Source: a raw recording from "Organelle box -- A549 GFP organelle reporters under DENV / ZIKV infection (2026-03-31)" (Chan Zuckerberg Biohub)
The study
Live A549 human lung adenocarcinoma cells, each well carrying one GFP-tagged organelle marker, were filmed in 3D under Dengue virus infection, Zika virus infection or no infection (two uninfected wells). The collection follows organelles over time in these conditions.

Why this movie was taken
It is one of 17 uninfected control fields with this marker, from well A2; it was not chosen for what it shows and may be uneventful. Left: GFP-tagged TOMM20, marking the mitochondrial outer membrane, as a maximum projection that may not span the cells' whole depth. Right: label-free phase of the same field, one plane. No channel reports infection, and no nuclear or cell-membrane channel is shown. Spinning-disk confocal; 0.352 µm per pixel. Only 4 frames, at 0, 6, 12 and 18 h after the first, so cells can move, divide or detach unseen between frames. Fluorescence is reduced in size, with fixed contrast and gamma 0.7; the brightest parts can saturate. Bleaching, drift and focus are uncorrected. Fields of one well may overlap and are not independent replicates.

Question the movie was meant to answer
Without virus, what do the mitochondrial signal, cell shape and cell coverage look like over 18 h, and does any of them change, as a baseline for the infected wells?

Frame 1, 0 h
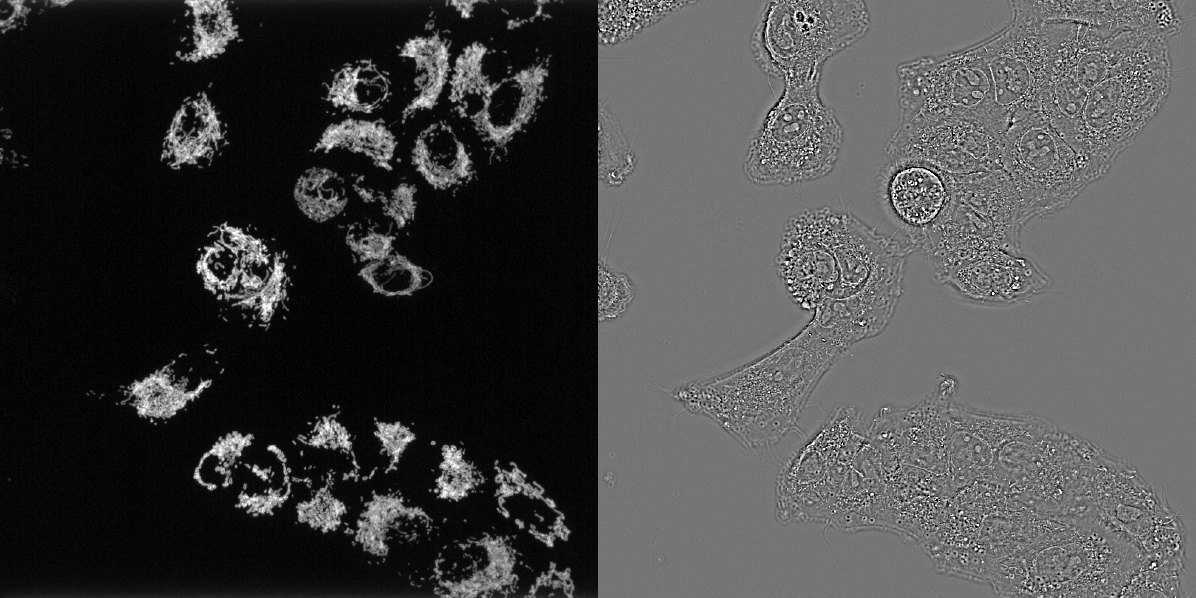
These are A549 lung carcinoma cells, epithelial cells that grow as adherent islands and carry GFP-tagged TOMM20, a receptor of the outer-membrane complex that imports proteins into mitochondria. The marker therefore outlines mitochondria but does not report their membrane potential or ATP output. Mitochondria normally fuse, divide and travel along microtubules, so their shape reflects the balance of these processes. In other work, dengue and Zika viruses shift that balance, toward elongation or fragmentation depending on the study (reviewed in PMC7785723); this uninfected field shows how much cells vary and change without virus.

At the start, most cells are well spread and attached, in an upper island, a smaller middle cluster and a lower island, with open substrate over about half the field, leaving room to migrate and proliferate. Their mitochondria cluster around dark nuclear voids and thin out toward the flat margins. Shape already differs between neighbours: one cell at the edge of the upper island has long filaments wrapping its nucleus, while several in the lower island hold short rods and rounded, swollen-looking granules. Such granules alone therefore cannot be read as infection. Nor can surface spheres, probably blebs or vesicles, which already stud the rim of a middle-cluster cell. Signal also differs between cells, probably through unequal tag expression and mitochondrial packing. One phase-bright, rounded cell beside the upper island shows no nuclear outline, and its mitochondria fill the body around a sparse zone crossed by a few long filaments. It may be entering mitosis, although the filaments show that its mitochondria are not fully fragmented; without a chromatin marker, detachment or early death remains possible.

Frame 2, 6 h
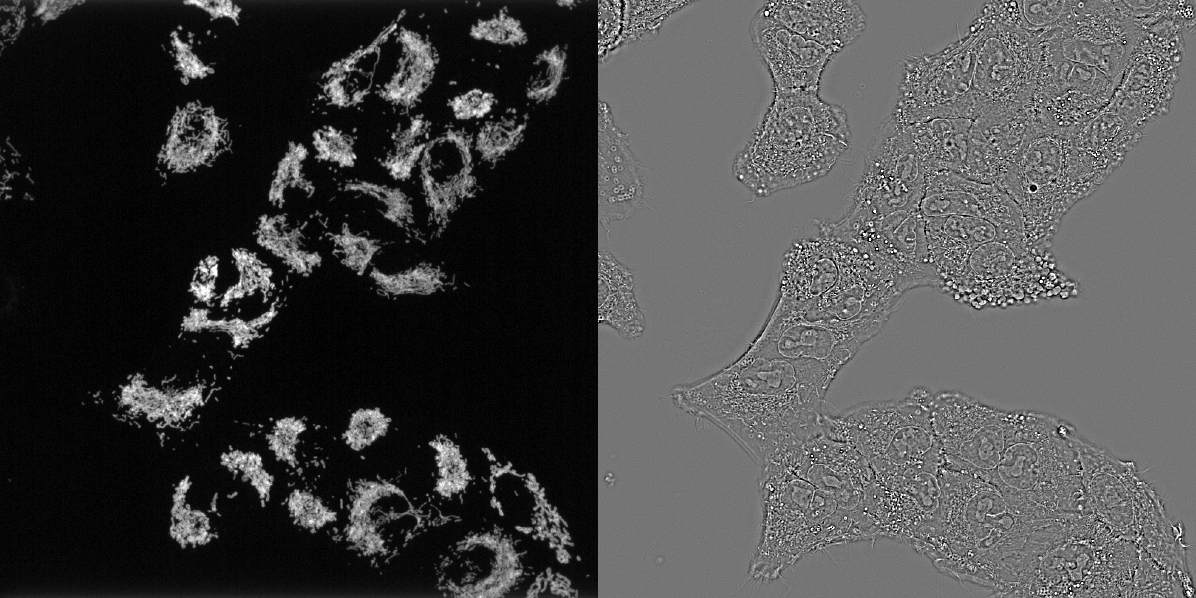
Over six hours the cells stay attached and keep spreading and migrating, so the islands join up. The bridge between the upper island and the middle cluster has widened, and the lower island's flat margin now reaches that cluster across what was open substrate. Lamellipodial crawling probably drives this.

The rounded cell is gone, and flattened cells with two separate mitochondrial masses lie at or near its place. This favours the mitotic reading over detachment or death: the cell probably divided and its daughters respread, though the division was not seen and neighbours could have moved in.

Mitochondria have been rearranged more than remodelled. In the edge cell with long filaments, the perinuclear ring has become a one-sided bundle of parallel filaments, probably moved along microtubules as the cell changed shape. Phase-bright spheres, blebs or vesicles, now crowd that cell's free margin, but its mitochondria remain filamentous, so death is not evident. Short, granular mitochondria persist in the lower island, so this variation belongs to the uninfected baseline.

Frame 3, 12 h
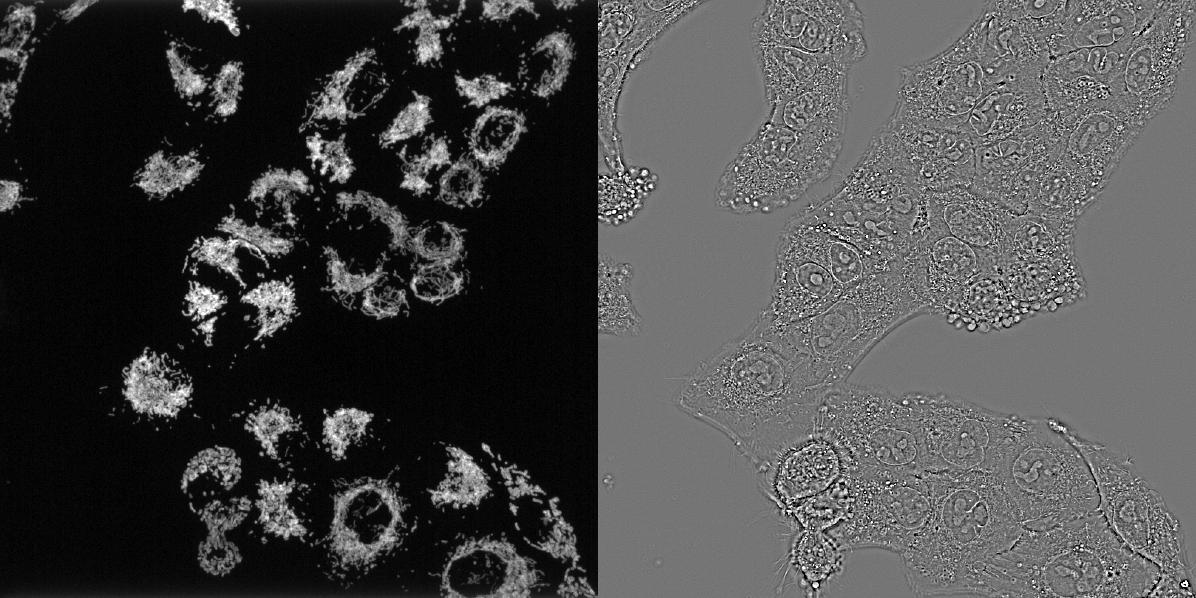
Migration and division probably keep reshaping the islands, but this interval also brings local contraction. At the left end of the lower island, where flat cells lay at 6 h, the cells have rounded up and pulled in their margin, leaving fine retraction fibres. One holds short, separate mitochondria in a crescent; below it, two mitochondrial lobes join through a narrow waist, which phase shows as a pinch between two cell bodies. Rounding plus short mitochondria suits mitosis, when Cdk1/cyclin B1 is known to phosphorylate Drp1 and promote fission (PMC3542011), and the waist is probably cytokinesis. Without chromatin, contraction or early death remains possible.

At the upper island's sphere-crowded margin, three compact baskets of thin filaments now occupy the area of the parallel bundle. Three cells filled this corner at 6 h and about five do now, so division is likely, though neighbours could have moved in and the bundled cell can no longer be traced with confidence. The spheres persist there, while a heavily blebbed cell has appeared at the left edge of the field. In the small island beside the upper one, the narrow neck has filled out, and two nuclei lie where the lower cell had one, probably another division.

Elsewhere, a lower-island cell's mitochondrial arc has closed into a perinuclear ring, and neighbours remain granular. Despite the local contraction, covered area rises from about 58% to 63% of the field. Uninfected cells thus vary in shape and arrangement without an evident field-wide mitochondrial shift.

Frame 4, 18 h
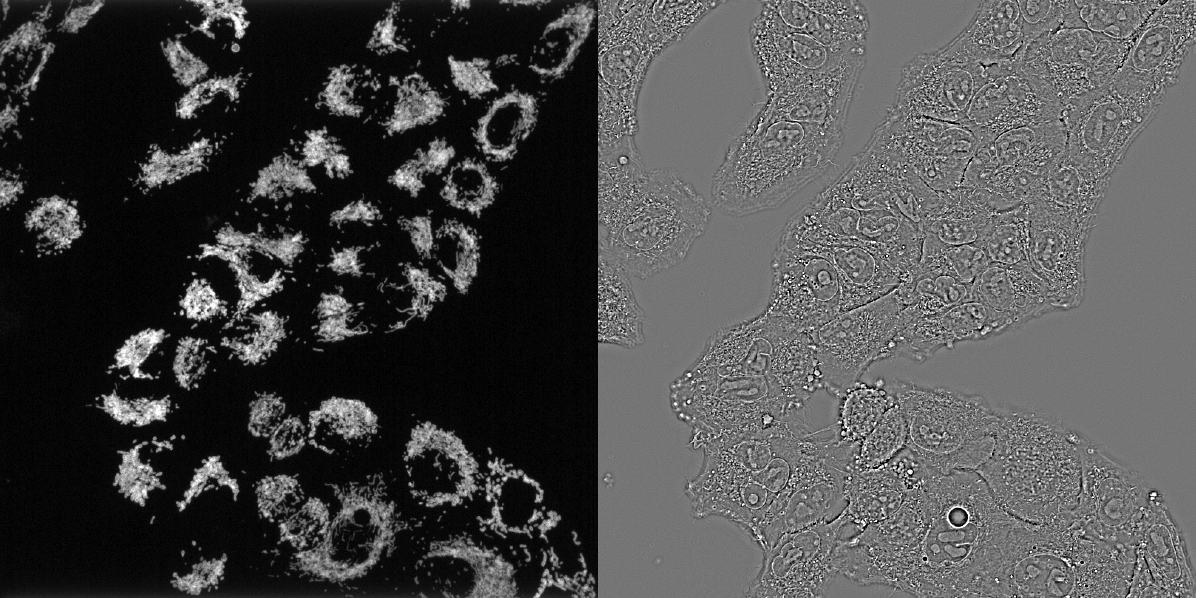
The uninfected cells are still proliferating and spreading: covered area reaches about 71% of the field, and mitochondrial masses become more numerous while their typical area stays near 150 µm², as expected if growth keeps pace with division. Where rounded cells sat on retraction fibres at 12 h, flat cells now adhere, favouring mitosis over death. One of them has three unequal nuclear profiles beside a single mitochondrial mass, perhaps a lobed nucleus or a faulty division. The large cell at the middle cluster's left tip has been replaced by two mitochondrial masses beside separate nuclei, probably its daughters. Two small, rounded, bleb-studded cells now abut at the junction with the lower island, probably soon after cytokinesis, and just below them two cells occupy the place of one, probably another division.

The sphere-crowded margin has smoothed, its baskets have opened into looser networks, and about seven cells share the corner that held five; a flat cell lies near the former blebbed cell at the left edge. Blebbing was therefore probably reversible, though replacement is possible. In the lower island's ring cell, a refractile sphere about 7 µm across at the edge of the nucleus coincides with a round mitochondria-free hole, perhaps a large vacuole or an overlying body.

Over 18 h, coverage grows while filaments and granules coexist: neither granularity, rounding nor blebbing alone marks infection.

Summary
Uninfected A549 cells proliferate and crawl as cohesive epithelial islands. TOMM20 marks the mitochondrial outer membrane, whose arrangement is normally set by fusion, fission and transport along microtubules. At 0 h the islands are separated by open substrate, with mitochondria gathered around nuclei as filaments in some cells and granules in others. By 6 h the islands have joined more broadly, and flat cells lie where a rounded cell sat, suggesting it divided. At 12 h cells at the lower island's left end have rounded on retraction fibres, with short mitochondria and one narrow waist, suggesting mitosis. By 18 h flat cells occupy that place and two small rounded cells abut nearby. Mitochondrial masses become more numerous throughout, but their typical area hardly changes; one corner of the upper island goes from three cells at 6 h to about seven. Division probably drives this, though arrivals from outside the field may contribute. Blebs or vesicles crowd one margin at 6 and 12 h but are largely gone there by 18 h. Mitochondria are repeatedly rearranged without an evident common shift in shape.

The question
The movie answers partly. Covered area rises from about 51% to 58, 63 and 71% of the field as islands widen and join; two other uninfected fields rise from 56 and 60% to 81%. One dengue-well and one Zika-well field also gain coverage, so growth alone does not separate the conditions. Most cells stay flat and attached, with individual rounding at 0, 12 and 18 h and some surface blebs or vesicles in every frame; widespread death is not evident. Total mitochondrial signal rises about 40%, because mitochondria occupy more of the field, while brightness within them stays within about 5%. Mitochondria remain largely perinuclear, and filaments and granules coexist in all four frames, with no obvious field-wide fragmentation or elongation; this is a judgement by eye. Small intensity changes cannot be interpreted, because bleaching and focus are uncorrected and bright parts may saturate. Six-hour gaps hide divisions and break cell identities, and a few fields cannot give the normal range.

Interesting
1. A cell at the lower island's right end keeps coarse, beaded mitochondria in all four frames, while neighbours differ. This could be a stable stressed or low-fusion state. The persistence is fairly certain, assuming it is the same cell; the cause is a guess. Frequent imaging with a potential dye, and photoactivation to measure fusion, would test it.

2. The upper island's free margin fills with spheres at 6 and 12 h, then smooths, while the cells there multiply; the rounded pair at 18 h is bleb-studded too. Blebs are known in spreading and dividing as well as dying cells (PMC6391022), so reversible blebbing around division is plausible; shed vesicles or replaced cells are alternatives. Confidence is moderate. Minute-scale imaging with membrane, chromatin and annexin V labels, with or without myosin inhibition, would distinguish them.

3. Large lower-island cells with wide mitochondrial rings show no visible division, while smaller neighbours multiply. They may be slow-cycling or polyploid; confidence is low. At 18 h one also contains or underlies a refractile sphere, at a mitochondria-free hole, and a flat cell where rounded cells had been has three unequal nuclear profiles, as a faulty mitosis or a lobed nucleus might give. A chromatin label, DNA content and a cell-cycle reporter would test these ideas; 3D membrane and lysosome imaging would identify the sphere.

